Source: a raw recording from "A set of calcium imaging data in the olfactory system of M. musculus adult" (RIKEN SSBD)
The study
In vivo two-photon GCaMP imaging of the adult mouse olfactory system (sensory neuron cell bodies, their axon terminals in glomeruli, and mitral/tufted cells), comparing activity during nasal airflow and during odors at several dilutions.

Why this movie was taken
It is one recording of a series that repeats several airflow rates (50, 100, 200) in the same field; this is rate 100 (probably mL/min), field posterior3, trial 1. It shows mitral/tufted cell dendrites in olfactory bulb glomeruli; the GCaMP variant is not recorded. Both panels show the same 509 x 509 µm field, 1.99 µm per pixel. Left: fluorescence in gray, fixed contrast. Right: dF/F against the mean of 0-9 s, with 4 µm blur: black no change, red +30%, yellow +80%, white +150% or more, blue -25%, cyan -50%. 104 frames, 0.429 s apart, 0.0 to 44.2 s from recording start. Stimulus times are not recorded; an onset near 13 s is only inferred from sampled trials of the series, and the end is unknown. Frames are a 3-frame running mean, without motion or bleaching correction; single sniffs are not resolved and fast flicker or banding may be aliasing.

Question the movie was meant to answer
Does calcium in mitral/tufted cell dendrites change during nasal airflow without an applied odor, and if so where, when and in which direction?

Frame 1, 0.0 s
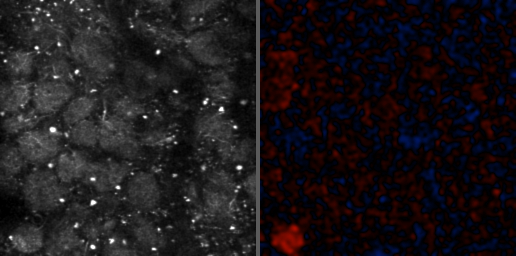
The mitral and tufted cells, the bulb's output neurons, send apical dendrites into glomeruli, where they branch into tufts. These tufts make up the rounded, faintly fibrous patches here, roughly 50-90 µm across, with a few brighter processes running between them. The darker gaps probably hold vessels and juxtaglomerular cells that lack the indicator.

In mice, each glomerulus generally collects axons from sensory neurons expressing one odorant receptor. Their glutamate depolarizes the tufts, and calcium enters through voltage-gated channels and NMDA receptors, while periglomerular and granule cells inhibit the same output neurons. Some sensory neurons are known to respond to mechanical force as well as odor, so airflow alone could excite some glomeruli and, through inhibition, quiet others. GCaMP reports that balance as a slow calcium average.

The network now appears to be in its pre-airflow state, and most tufts sit near their baseline with only unstructured noise. Two places differ: a glomerulus at the lower left corner and a glomerular area along the upper left edge start modestly above their own 0-9 s mean, with signal that fits glomerular outlines. This is probably spontaneous or breathing-linked activity, or decay from earlier input; a single frame cannot separate these from a settling baseline.

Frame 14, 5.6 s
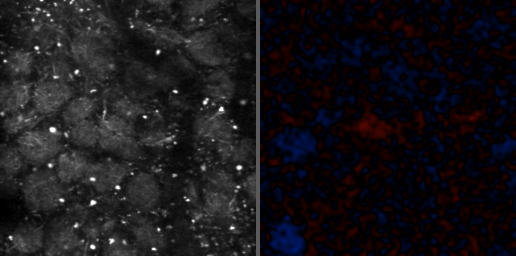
Before the inferred airflow onset, the glomeruli are fluctuating independently, with no sign of a shared response. The lower-left glomerulus falls from above its mean to below it by about 4.7 s and stays low, while the upper-left area has lost its early elevation by about 2 s. A left-central glomerulus starts slightly low, rises by 2.6 s, then drops below its mean at 5.6 s, just as a tuft in the central cluster is modestly raised.

These changes out of step, each filling roughly one glomerulus, argue against bleaching or a settling baseline as the main cause. In other work, mitral and tufted cells of one glomerulus share sensory input and are coupled by gap junctions and glutamate spillover, so their tufts tend to rise and fall together. Ongoing input and local inhibition probably set these swings, though slow sampling could alias breathing rhythms. Because the baseline averages these swings, "below mean" need not mean active suppression. Any airflow effect must exceed or outlast them.

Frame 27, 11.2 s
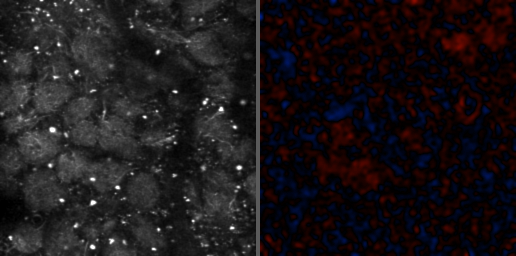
Mitral and tufted cells are still active glomerulus by glomerulus, with no shared response. Tufts of the left-central glomerulus climb from below their mean at 5.6 s to above it at 7.3 s, fall below it again by 8.6 s, and are near baseline at 11.2 s. Such swings over one to two seconds fit brief bursts of calcium entry followed by clearance, although aliased breathing could look similar. The lower-left glomerulus returns near its mean around 7.3 s, dips again, then recovers by 11.2 s, so its low state was not lasting suppression.

From about 10.3 s, modest elevations appear elsewhere: an upper-right glomerulus is raised at 10.3 and 11.2 s, and adjoining tufts below the central cluster rise by 11.2 s. These precede the inferred airflow onset and match earlier swings in size, so they are probably spontaneous. Because that onset is uncertain, early recruitment remains possible; persistence or spread would support it.

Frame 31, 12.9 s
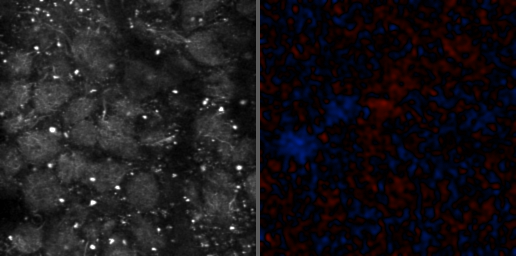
The glomeruli keep changing independently, and the elevations seen at 11.2 s do not build into a response. Calcium in the tufts below the central cluster is back near its mean by 12.0 s, and the upper-right glomerulus fades to a weak trace by 12.4 s. This lack of persistence weakens the idea of early airflow recruitment.

A small glomerulus at the upper left of the central cluster stays below its mean throughout, the low signal filling most of its outline by 12.0 s. The left-central glomerulus drops below its mean again at 12.9 s, as tufts just right of the small glomerulus become modestly raised. These opposite changes in near neighbours rule out a uniform brightness shift. They may reflect less spontaneous sensory drive, or inhibition by periglomerular cells, which calcium alone cannot separate. The newest changes fall close to the inferred onset, but they are no larger than earlier swings.

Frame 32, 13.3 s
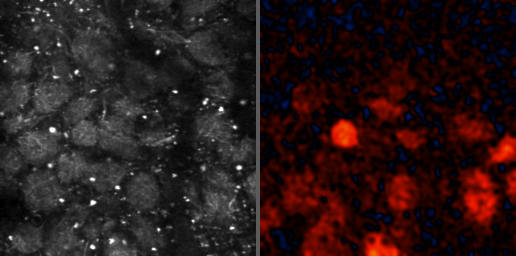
Many glomeruli now switch on together, the first change that exceeds the earlier independent swings. Within one frame step, mitral and tufted tufts rise in a compact round glomerulus of the central cluster, in several along the right edge and lower right, and in one at the bottom edge, with the strongest near +35%. Weaker rises fill other glomeruli in the lower half and centre. The timing fits the inferred airflow onset, and repeat trials of this field step up at the same moment, so the change is locked to the stimulus; frame averaging blurs it by about one frame.

Sharp glomerular outlines and a nearly unchanged upper field argue against movement or a global brightness shift. Sensory axons probably deliver a synchronous burst of glutamate, opening calcium routes in the tufts. The patchiness suggests that receptor-defined inputs differ in sensitivity to airflow, as reported for sensory axons elsewhere [PMC13116878], though trace odor in the air could also select them. The left-central and small upper-left glomeruli of the cluster return close to their means, so their low state was transient; clear suppression is not yet visible.

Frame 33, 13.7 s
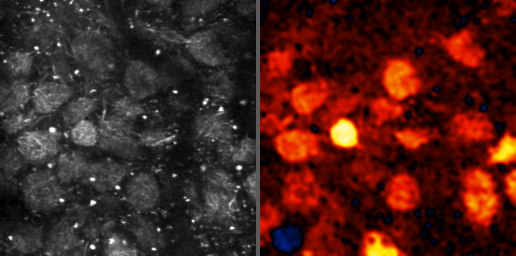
The airflow response is both growing and spreading: tufts that switched on first keep gaining calcium, and a second set of glomeruli joins about 0.4 s later. The compact round glomerulus triples its rise, from about +35% to +115%, and those at the right and bottom edges reach about +80%. Frame averaging could produce part of this climb, but not the different order among glomeruli. The upper-central glomerulus, almost silent at 13.3 s, now stands out even in raw fluorescence at nearly +50%, and the upper-right, left-central and upper-left-edge glomeruli rise with it. These late groups probably receive slower sensory input, or were briefly held back by inhibition.

The lower-left glomerulus goes the other way, starting down to about -8% across its whole outline while most others rise. That is no deeper than its spontaneous dips, so depth alone would not mark it as a response; but the same glomerulus starts to fall at this moment in repeat trials, which ties the dip to airflow. Its timing suggests inhibition recruited by active neighbours, through periglomerular or short-axon cells, or loss of tonic sensory input.

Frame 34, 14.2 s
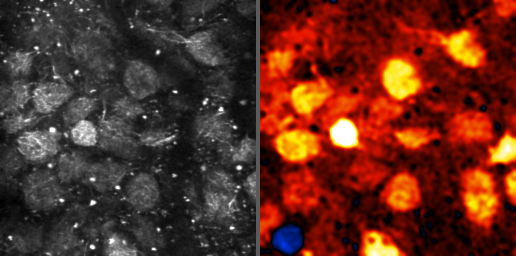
Excitation is still building in nearly every responder, early and late alike. Calcium in the upper-central and upper-right tufts climbs from about +50% and +30% to +90% and +70%, and two left-central glomeruli reach about +70%. The early glomeruli at the right and bottom edges keep pace, going from about +80% to +120%. The lower-right glomerulus gains least, from about +43% to +57%, so calcium entry there is probably approaching balance with clearance, or is held by local inhibition. The compact round glomerulus climbs to +150%, the top of the scale, so its true peak is hidden. Its mitral and tufted cells probably receive the strongest drive.

Thin processes running from the upper-right and one left-central glomerulus also brighten, probably dendrites of the activated cells as calcium rises beyond the tufts. The weak rise between glomeruli may be neuropil or out-of-focus light.

The lower-left glomerulus deepens to about -14% as excitation grows, already lower than its spontaneous dips, which fits inhibition; consecutive frames share data, so persistence is not yet established.

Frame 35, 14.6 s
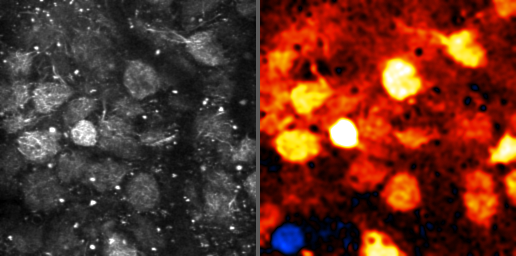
The airflow response is splitting into sustained and early-fading glomeruli. Calcium in the upper-central tufts keeps climbing, from about +90% to well above +100%, and the tufts just right of the compact round glomerulus gain modestly, while that glomerulus stays off scale. The lower-right glomerulus passes its peak and slips from about +57% to +42%, as do a weaker one above it and a weak responder at the lower left of the central cluster, which loses about half its rise. In these tufts clearance now exceeds calcium entry, probably because sensory drive adapts or periglomerular inhibition cuts it.

The lower-left glomerulus deepens to nearly -20% with its outline intact, about twice the depth of any spontaneous dip before airflow. That strengthens the case for inhibition or lost tonic input during airflow. The tissue beside it, briefly raised at onset, drops back to just below its mean, but patchily and without a glomerular outline, so spreading suppression is not shown; banding or neuropil dimming could contribute.

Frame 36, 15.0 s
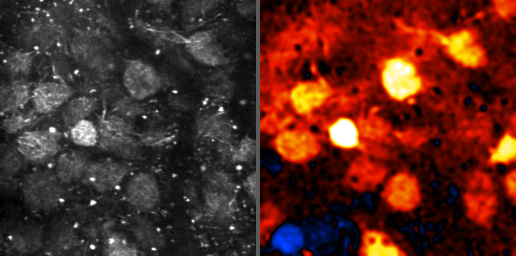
Decay is now overtaking excitation across most of the field, but at different rates. The lower of the two left-central glomeruli loses most, from about +85% to +50%, and the lower-right glomerulus keeps sliding. The upper-right and upper left-central tufts, late recruits like it, have also passed their peaks. The upper-central glomerulus holds above +100%, and the compact round one stays off scale. Unequal fading beside steady neighbours suggests that sensory adaptation or local inhibition differs between glomeruli, since indicator decay alone would not keep some tufts high.

The lower-left glomerulus reaches about -21%, and its fall is slowing. The tissue beside it, patchy at 14.6 s, is now a more continuous area slightly below its mean with a rounded far edge, and a small patch at the left edge also falls below baseline. Low calcium thus extends beyond one glomerulus, consistent with inhibition recruited by active neighbours. These areas are shallow and their borders less sharp than those of the excited glomeruli, so neuropil dimming remains possible; the bright puncta of the field show no matching loss, which makes a focus shift less likely.

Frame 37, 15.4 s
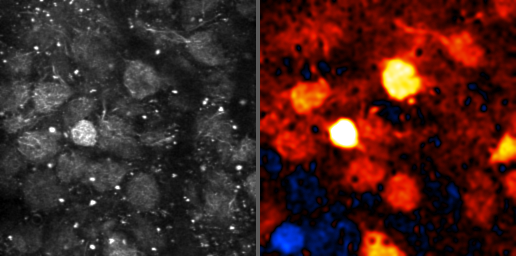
Calcium is now falling in nearly every visible responder, while low-calcium areas widen. The lower left-central tufts drop from about +50% to +25% and the upper-right tufts from about +70% to +35%; their upper left-central neighbour falls too but keeps about +50%. The upper-central glomerulus, steady at 15.0 s, has now started down, to about +110%. The compact round one remains off scale, so any decline there is hidden. Such persistence probably means that drive continues in the strongest inputs while others adapt or are inhibited.

The lower-left glomerulus levels off near -21%, after falling progressively for about 1.7 s. A large dim glomerulus above it slips below its mean, and a patch of tissue just below the upper-central glomerulus does the same. Both places were weakly excited a second earlier, by about +25-35%, so they are undershooting after excitation rather than being suppressed from the start. That fits inhibition outlasting sensory drive, but the dips are shallow with uneven borders, and the weak rise between glomeruli is fading too.

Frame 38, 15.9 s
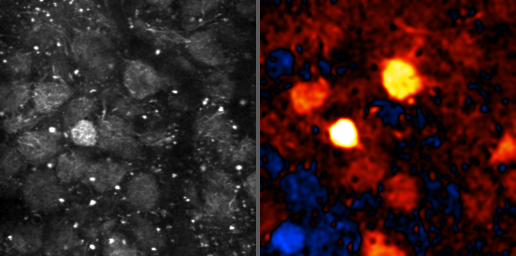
The airflow response is narrowing to a few strongly driven glomeruli as calcium clears from the rest. The upper-right tufts drop from about +35% to +15% and the lower left-central ones to a patchy trace, while the right-edge glomerulus falls from about +75% to +40%. The upper-central glomerulus also declines, to about +90%. The compact round one stays off scale over most of its area but dips below the ceiling along its lower margin, the first hint that its calcium may be falling too. Persistent input probably slows decay in these two.

Meanwhile a rounded glomerulus near the upper left edge, which had risen to about +50% at 14.6 s, falls below its mean, and the large dim one now fills more of its outline. An excited glomerulus that undershoots within about 1.3 s suggests inhibition or a loss of tonic input following its own activation, and the glomerular shapes argue against a focus shift. The lower-left glomerulus holds near -21%, but the tissue beside it is patchy and only about -8%, so low calcium there is less secure.

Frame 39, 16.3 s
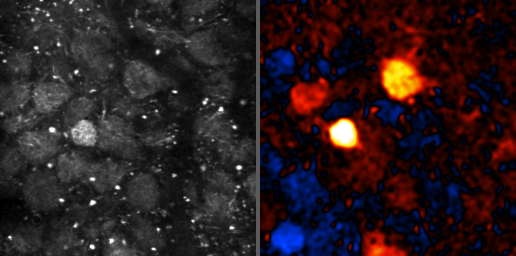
Excitation keeps draining from the weaker glomeruli, and low calcium now reaches deeper into the central cluster. The right-edge tufts lose most of their remaining rise, from roughly +40% to +15%, and the upper left-central tufts fall to about +25%. The upper-central glomerulus declines more slowly, to about +75%, with its side away from the cluster fading most; dendrites sharing this glomerulus may differ in input or inhibition. The compact round glomerulus dips below the ceiling over slightly more of its margin, supporting a decline there too.

The small glomerulus at the cluster's upper left drops below its mean. It had been excited to about +40% at 14.6 s, so this is an undershoot after airflow excitation; repeat trials show it too, including those in which the glomerulus was not low before onset, so it is not just a return to the earlier low state. The low area below the upper-central glomerulus spreads irregularly away from the cluster, without a clear glomerular outline, so it could be neuropil dimming or lateral inhibition. The lower-left, large dim and upper-left-edge glomeruli stay low, which favours lasting suppression over noise.

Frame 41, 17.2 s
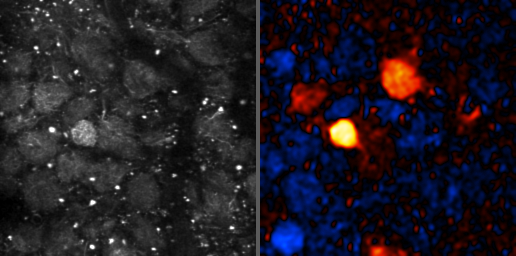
The strongest inputs are now declining too, so calcium in nearly all the airflow-excited tufts is draining. The compact round glomerulus drops off the ceiling across its whole area by 17.2 s, to about +110%, confirming the decline hinted at along its margin. The upper-central tufts fall from about +75% to +47% and the upper left-central ones from about +26% to +17%, a similar fraction. The right-edge response is gone by 16.7 s. Airflow probably continues: in a repeat at the higher rate, the right-edge, upper-central and compact glomeruli keep a raised level until about 23 s. The fading here therefore more likely reflects adapting sensory drive or inhibition than the end of the stimulus.

Low calcium becomes more widespread. The small cluster glomerulus now fills its outline below the mean, and the lower left-central glomerulus, excited earlier, undershoots baseline. A broad glomerulus left of the upper-central one also dips. Undershoot after excitation fits lingering periglomerular inhibition or reduced tonic input; it recurs in the same glomeruli in repeats, though the shallowest dimming could be lost neuropil signal. The lower-left glomerulus remains the clearest case, near -22%.

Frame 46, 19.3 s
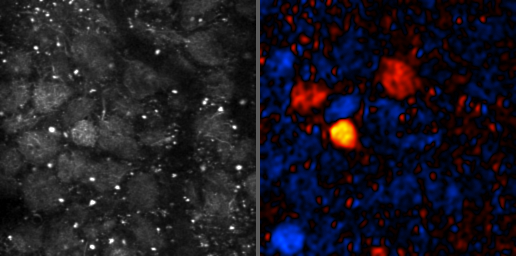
The excited glomeruli are separating into tufts that continue to lose calcium and tufts that have stopped falling. The compact round glomerulus drops steadily from about +110% to +65%, and the upper-central one from about +47% to +20%, while the weak rise right of the compact glomerulus is gone by about 18 s. The upper left-central tufts instead hold near +20%, with a slight gain after 18 s. Calcium clearance alone would not produce that plateau, so these mitral and tufted cells probably still receive sensory drive, or are being released from inhibition.

Low calcium is also sorting itself out. The lower-left glomerulus stays near -22%, deeper and longer than its earlier spontaneous dips. The small cluster glomerulus deepens to about -14%, and the upper-left-edge one holds near -12%, both across their outlines although both were excited at onset. These favour sustained inhibition or reduced tonic input. The large dim glomerulus drifts slightly back toward baseline, while the area below the upper-central glomerulus stays a shallow -8%, so those decreases are weaker or partly neuropil dimming.

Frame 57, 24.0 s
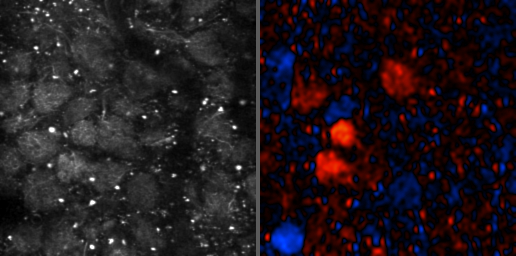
A second, stimulus-locked change begins: glomeruli that barely joined the onset response now become active. Tufts just below the compact round glomerulus show only a weak, transient rise around 21 s, then jump to nearly +30% by 24.0 s, visible in raw fluorescence too. Repeat trials of this field at all three flow rates show the same jump at 24.0-24.5 s, so it is not a spontaneous burst. In a higher-flow repeat, still-active glomeruli also start to drop after about 23.2 s, roughly 10 s after onset. Airflow therefore probably ends just before this rise, making it an off response, perhaps release from inhibition. Neurons around glomeruli are known to respond to odor offset [PMC3578271].

The compact round glomerulus drains from about +65% to +35% by 22 s and then holds, while the upper-central one stays near +15-20%, suggesting continued drive. The upper left-central tufts hold until 21 s, drop by 22.3 s, then partly recover, so their input or inhibition fluctuates.

Shallow low calcium lifts across much of the field by 24.0 s. The lower-left glomerulus is still near -20% after about 10 s, favouring glomerulus-specific suppression or reduced tonic input, and the upper-left-edge glomerulus also remains low.

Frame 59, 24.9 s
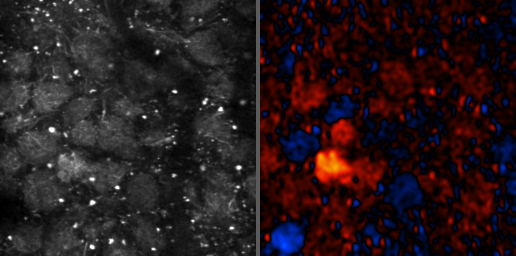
The second change spreads across the field, as expected if airflow has just ended. Tufts just below the compact round glomerulus climb from about +30% to +50%, mostly by 24.5 s, and adjoining tufts beside them gain weakly by 24.9 s. Left-edge tufts and those right of the small cluster glomerulus rise by about 10%. Over the same 0.9 s, glomeruli that still held an airflow response lose it: the compact one falls from about +33% to +20% after seconds of holding, and the upper-central and bottom-edge ones lose half or more of their plateaus. Sensory input to these has probably stopped; the newly active tufts may also recruit inhibition through periglomerular cells.

The lower left-central glomerulus, near baseline at 24.0 s, sinks slightly below its mean across its outline, which could be local inhibition. The upper-left-edge glomerulus instead rises almost to baseline, and lower-right tufts gain slightly, so the change is not general suppression. The lower-left glomerulus is still low, near -17%, but has begun to ease. These opposite changes arrive together and recur in repeats, which supports a stimulus offset, although no stimulus record confirms it.

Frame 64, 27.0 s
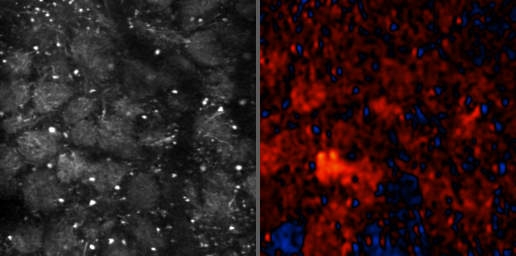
The network is moving out of its airflow pattern: the strongest airflow responder has nearly lost its calcium, and the suppressed glomeruli are being released together. The compact round glomerulus falls from about +20% to +10% by 25.3 s and stays weak, and the bottom-edge plateau is gone, which suggests lost sensory drive. The small cluster glomerulus recovers to its mean by 26.2 s, the upper-left-edge one overshoots it, and the lower left-central one ends slightly above it. Tufts just below the compact glomerulus stay near +50% until 26.2 s and then ease to about +36%; the glomeruli beside them recover while they are still high, so their local inhibition is unlikely to explain the earlier dips.

Tufts right of the small glomerulus rise by 25.3 s, then left-edge tufts and right-edge tufts and processes. This fits rebound or returning spontaneous input, though a faint, diffuse rise in the background could exaggerate recovery. The lower-left glomerulus climbs steadily from about -17% to -8%, more than half of its recovery. It starts to recover with the others and remains low only because it had farthest to return. Airflow ending remains an inference, strengthened by the same release in repeat trials.

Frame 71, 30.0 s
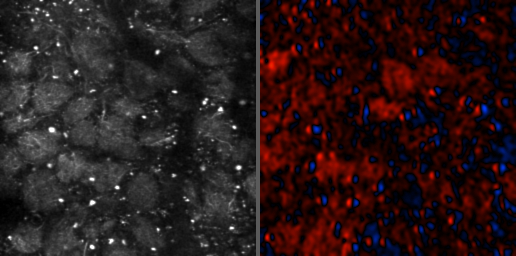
The longest and deepest suppression lifts, and glomerulus-by-glomerulus activity resumes on top of a slow, shared after-rise. The lower-left glomerulus crosses its mean at about 28 s and ends about +11% above it. Its return takes about 4 s from the first easing near 24 s, and repeat trials cross baseline at 26.6-28.7 s. A glomerulus-sized recovery tied to the stimulus fits release from inhibition or return of tonic sensory input, not bleaching or drift. The dim round glomerulus in the lower centre also rises from just below its mean to near baseline by about 28.5 s.

Tufts just below the compact round glomerulus hold near +32% until 28.7 s, then fall to about +15% by 30.0 s, so their off response is finite. Left-edge, upper-left-edge and cluster tufts right of the small glomerulus stay +13-20% above baseline, as they do in repeats; this suggests rebound, though some brightening of the upper field may be a small focus or brightness change. Meanwhile, the lower left-central glomerulus dips at 28.3 s and rebounds by 29.6 s, and upper-central tufts rise afresh to about +12% at 29.6 s. These staggered swings resemble pre-airflow activity, probably spontaneous input and local inhibition.

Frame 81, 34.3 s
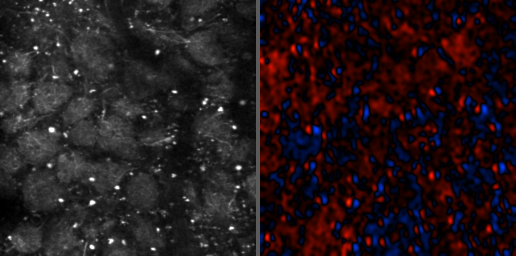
Mitral and tufted cells are active glomerulus by glomerulus while the shared after-rise slowly fades. The upper-left-edge glomerulus peaks at 30.9 s, near +24%, and stays about 15% above its mean. The upper left-central tufts rise by 31.3 s, and the small cluster glomerulus beside them is highest around 32.2-33.0 s, near +17%. Both ease to about +6% by 34.3 s. The upper-right glomerulus rises around 31.3 s, fades by 32.2 s and rises again. Unlike the changes at airflow onset and offset, swings of this kind do not line up between repeat trials, which supports independent sensory input, though aliased breathing cannot be excluded.

The lower left-central glomerulus moves the opposite way, falling slightly below its mean across its outline around 32.6 s, easing, then dipping again by 34.3 s after those neighbours have quieted. Their lateral inhibition therefore cannot easily explain the second dip; reduced tonic input could.

The lower-left glomerulus stays modestly raised until about 33.5 s, then eases, so its airflow-period suppression has not returned. The burst below the compact glomerulus ends, and the diffuse drop across the lower half may be part of the fading after-rise or a neuropil change.

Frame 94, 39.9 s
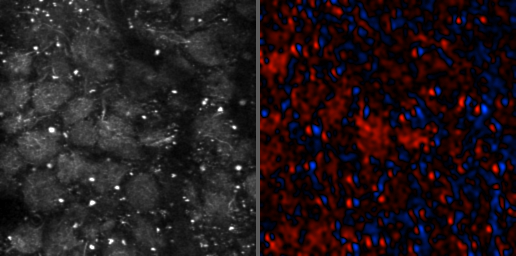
Mitral and tufted cells keep cycling through short events in single glomeruli or neighbouring pairs, with no return of the airflow response. The small cluster glomerulus rises at 35.2 s, falls back by 36.0-36.5 s and rises again at 37.8 s; the upper-central glomerulus is raised around 36.0 s, then fades.

The lower left-central glomerulus recovers by 35.2 s but dips again near 36.9 and 39.1 s, when the small glomerulus is quiet. That argues against inhibition from this neighbour. With the dips at 32.6 and 34.3 s, the spacing is roughly 2 s, so breathing-linked input aliased by slow sampling is now at least as plausible as irregular loss of tonic drive. Each dip is only about 4-5%, so the rhythm is tentative.

The clearest event comes last: the large glomerulus on the right side of the cluster and its neighbour farther right rise together by 39.1 s and reach about +14% at 39.9 s, probably through shared timing of sensory input. That is no more than a small fraction of the onset response in the strongly driven glomeruli. The lower-left glomerulus stays above its mean, so its suppression has not returned.

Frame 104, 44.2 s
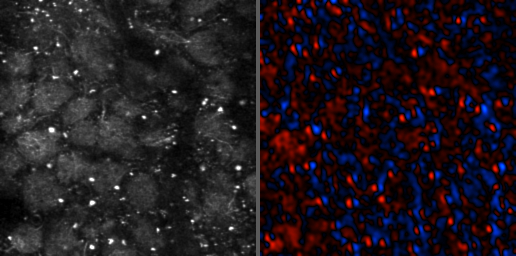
Mitral and tufted cells end the recording in independent glomerular activity, without a second shared response. The large right-side cluster glomerulus stays raised until about 41.2 s and is near its mean by 42.1 s, whereas its right-hand neighbour fades from 40.3 s, so their joint rise was brief. The small cluster glomerulus peaks near +15% around 40.8-41.6 s, then drains to about +6% by the end, while a dim glomerulus farther up has a shorter rise. Spontaneous sensory input followed by calcium clearance probably explains these events.

The lower left-central glomerulus shows no clear new dip; instead its tufts climb from about 42.1 s to near +9% at 44.2 s. This weakens the regular breathing-linked rhythm suggested at 39.9 s and favours irregular input or inhibition.

The lower-left glomerulus ends about 10% above its mean, so its airflow-period suppression was reversible. The shallow low signal in the lower half lacks glomerular outlines and may be neuropil dimming.

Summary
Mitral and tufted cells receive sensory glutamate in glomerular tufts, where local interneurons can inhibit them; GCaMP reports the resulting calcium. Until 12.9 s, glomeruli fluctuated independently. At 13.3 s many rose together, and by 13.7 s more had joined while the lower-left glomerulus began a fall that levelled near -21% by 15 s. Most responders peaked by 14-15 s and faded at different rates. The compact round glomerulus reached the +150% ceiling and the upper-central one about +127%; both declined slowly, probably because their sensory drive persisted. Several glomeruli excited at onset then sank about 10% below baseline.

Around 24-25 s a second coordinated change came: tufts below the compact glomerulus rose to about +50%, remaining plateaus collapsed, and suppressed glomeruli began to recover. The same change recurs in repeat trials at all three flow rates, so it is stimulus-locked and probably marks the end of airflow. The lower-left glomerulus regained baseline near 28 s. A weak after-rise faded while glomeruli fluctuated independently again, with no third shared event by 44.2 s.

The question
Yes for whether, where, when and direction, with the cause still inferred. Calcium changes in both directions and in selected glomeruli. The 13.3-13.7 s frames show synchronous rises in the compact round, right-edge, lower-right and bottom-edge glomeruli, then the upper-central, upper-right and left-central ones, far above the earlier swings. The lower-left glomerulus shows the clearest decrease, from 13.7 to 27.5 s. The small cluster and upper-left-edge glomeruli show excitation followed by undershoot. Tufts below the compact glomerulus respond mainly near 24 s. Three further trials at this rate, and one each at rates 50 and 200, repeat this map and timing, whereas the fluctuations before airflow do not repeat.

Without stimulus and breathing records or a no-airflow control, trace odor, altered breathing or arousal remain possible. Percentages are compressed because the detector offset was not subtracted.

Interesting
1. The lower-left glomerulus stayed low for about 14 s and began recovering with the change at 24 s. Its mitral and tufted cells may be inhibited by neighbours or lose tonic input. The decrease is well supported and repeats; its mechanism is not known. Imaging sensory terminals in the same glomerulus, with and without local GABA receptor block, could separate these.

2. Glomeruli differed in timing: the lower-right tufts rose early and had lost half their peak by 15 s, whereas the upper-central ones joined later and lasted longer. Receptor-specific sensitivity, adaptation or inhibition could explain this. The order repeats across trials, though exact latencies are blurred by frame averaging. At rate 200 several glomeruli kept a plateau until about 23 s, so flow strength may set how long they respond. Faster paired imaging of terminals and tufts at several flow rates, with filtered air, would test it.

3. Tufts below the compact glomerulus rose only about 13% at onset but about 50% from 24 s. Repetition in every trial examined makes an off response or rebound much more likely than spontaneous input, and off responses to odor are known in neurons around glomeruli [PMC3578271]. Since all trials appear to share one airflow duration, a delayed response to onset is not excluded; varying that duration would decide.

